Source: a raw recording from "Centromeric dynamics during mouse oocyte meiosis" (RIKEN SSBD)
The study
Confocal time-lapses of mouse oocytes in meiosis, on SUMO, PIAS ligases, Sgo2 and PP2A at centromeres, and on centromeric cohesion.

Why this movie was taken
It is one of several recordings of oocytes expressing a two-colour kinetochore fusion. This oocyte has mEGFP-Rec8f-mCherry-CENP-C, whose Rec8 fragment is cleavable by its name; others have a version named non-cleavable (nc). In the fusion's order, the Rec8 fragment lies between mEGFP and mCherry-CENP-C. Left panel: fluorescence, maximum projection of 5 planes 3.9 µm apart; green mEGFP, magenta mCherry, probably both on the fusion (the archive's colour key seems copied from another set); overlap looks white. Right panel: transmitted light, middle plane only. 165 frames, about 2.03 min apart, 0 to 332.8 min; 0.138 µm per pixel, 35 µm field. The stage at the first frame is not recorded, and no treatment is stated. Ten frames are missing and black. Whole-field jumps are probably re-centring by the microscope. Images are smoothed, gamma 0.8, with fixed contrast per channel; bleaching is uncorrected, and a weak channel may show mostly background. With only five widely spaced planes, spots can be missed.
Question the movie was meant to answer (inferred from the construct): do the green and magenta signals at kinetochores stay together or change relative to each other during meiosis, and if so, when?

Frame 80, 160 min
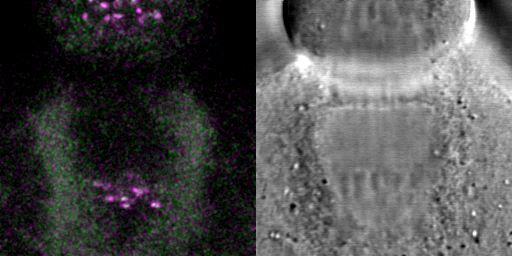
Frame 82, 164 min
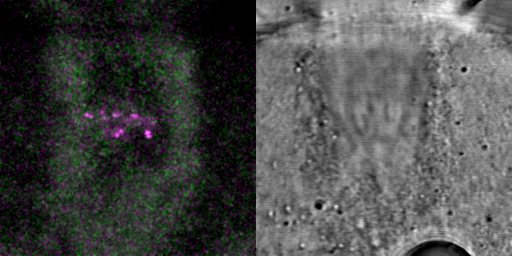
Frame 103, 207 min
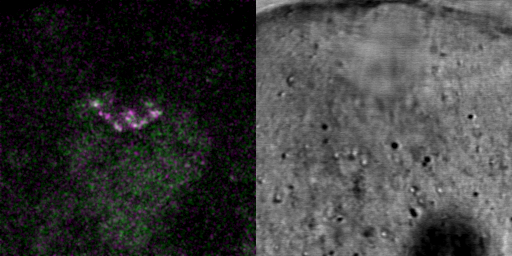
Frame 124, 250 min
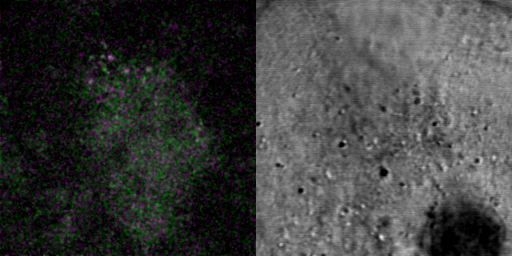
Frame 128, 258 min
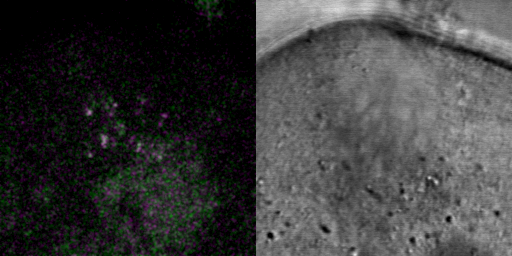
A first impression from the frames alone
Polar-body kinetochores carry mEGFP again, suggesting the sensor is rebuilt independently of the oocyte. Seen: the outward set is mCherry-dominated at 156-160 min, leaves view, and many polar-body kinetochores carry both fluorophores from about 294 to 333 min. The furrow had nearly closed by 187 min, just before the oocyte's own recovery began at about 189 min. Inference: the polar body probably reloaded intact fusion from inherited protein or mRNA and shut separase off by itself. Abscission was not resolved, so exchange through a bridge is possible.

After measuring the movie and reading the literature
Polar body centromere sensor turns green again
In two of two polar bodies that could be checked, chromosomes that had lost the green half of a protein-cutting sensor later carried it again relative to the red half, but neither was watched while this happened and the movies cannot show whether the polar body did it by itself.

What is missing comes first. No movie bleaches one compartment, traces a bridge or blocks translation, and neither polar body was in view while its signal changed. The claim that a polar body rebuilds the sensor independently is therefore untested.

The sensor links mEGFP to mCherry-CENP-C through a Rec8 piece, so separase should free the green half and leave mCherry on the kinetochore. In this oocyte both sister groups lose green as homologs part. The outward group falls from about 0.8-0.9 to 0.35, then leaves view. When the polar body returns, 14 of 18 frames read 0.65-0.96 and four are lower. Green at mCherry-picked spots beats random positions in 8 of 8 frames tested. The first reader's observation holds as a ratio.

Absolute green does not rise in this polar body (43 to 31) while magenta falls from 103 to 37. Alone, that could be loss of cut molecules or faster mCherry fading. The second usable cleavable movie, L10, shows more: 0.37-0.58 at separation, then 0.69-1.25 in 20 of 20 later frames, with green rising from 43 to 103 and magenta from 85 to 104. So the ratio recovers in 2 of 2 polar bodies, and net green rises in 1 of 2.

The control weakens the case in part. In the one non-cleavable polar body green rose from 64 to 116, and the ratio from 0.72 to 1.01, without cleavage. Its polar body was also greener than its oocyte, so the similar gap in the main movie says nothing about cleavage. Position or background can thus shift the ratio; the roughly twofold changes in the cleavable movies exceed most of that drift, against a single control.

These are maximum projections of five planes 3.9 µm apart. Each colour's maximum could come from a different plane, and spots can be missed, which adds scatter and could produce part of the absolute change. Saturated early magenta pixels would hide, not create, a low early ratio.

The best explanation is exchange of cut for intact sensor once separase falls, as in the oocyte, whose own ratio recovers at about 190-200 min. Separase re-inhibition after meiosis I is known. The intact protein may be inherited, locally made, or delivered through the midbody bridge. L10 recovered by about 84 min, before the distinct midbody remnant seen at about two hours in published imaging.

The nearest opened paper, PMC12017502, reports sensor cleavage in oocytes at anaphase I; only the later polar-body recovery is left as new. The probable source paper could not be read.

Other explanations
1) Position, depth or background change raises PB green and ratio (about 12%). For: in the non-cleavable PB green rose 1.8-fold and mCherry 1.3-fold with no cleavage, ratio 0.72 to 1.01 (frames 64-72); PB exceeds oocyte in ratio there too. Against: the rises in MAIN and L10 are larger (2.2- and 1.9-fold), and L10 green rose 2.4-fold with mCherry 1.2-fold. Control is one PB, so this is not excluded firmly. 2) mCherry fades faster than mEGFP (about 10%, mainly MAIN). For: MAIN green does not rise and mCherry falls 64%. Against: the non-cleavable PB dimmed in both colours late (frames 113-140) without a lasting ratio rise; L10 mCherry did not fall. The MAIN oocyte comparison no longer counts here, because the non-cleavable movie shows the same gap. 3) Noise, autofluorescence or spot selection (about 3%). Against: 8 of 8 frames beat the random-position null. 4) Supply through an open bridge: a sub-case of the best explanation, about 30%; not resolvable. 5) Selective loss of mCherry-only cut molecules: enough for MAIN alone, not for L10's net green rise.

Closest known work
Nearest opened: PMC12017502 (passages): separase sensor in mouse oocytes, eGFP lost and mCherry kept around anaphase I, Scc1 sensor on H2B with Rec8 timing checked. Same: cleavage logic and cell. Different: left as new here is only the later return of the green-to-red ratio on first polar body kinetochores, in 2 of 2 PBs; not in the passages I read. PMC12436617 (passages): chromosome cleavage sensor; separase inhibited again until metaphase II; no PB reloading in passages seen. PMC10654508 (passages): midbody cap; translation signal on the egg side of the cap and absent on the PB side; bears on the bridge rival. PMC4191886 (one passage): centrosomal separase sensors. PMC8629431 (passages): centromeric Rec8 cleavage by separase in oocytes. No report of PB sensor recovery came up in my searches, which cover only open papers' titles and abstracts.

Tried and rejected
Sum- and green-picked ratios: rejected as inflated by selection, though sum-picked values are given for L10. Noise and autofluorescence: rejected by nulls. PB-versus-oocyte difference as proof against bleaching: withdrawn, because the non-cleavable movie shows it too. Constant ratio in the non-cleavable PB: withdrawn, it drifts. Bridge or abscission in transmitted light: not resolvable. Order of PB and oocyte recovery: cannot be set, both PBs are out of view meanwhile. Recovery in L2 and L3: no late PB.

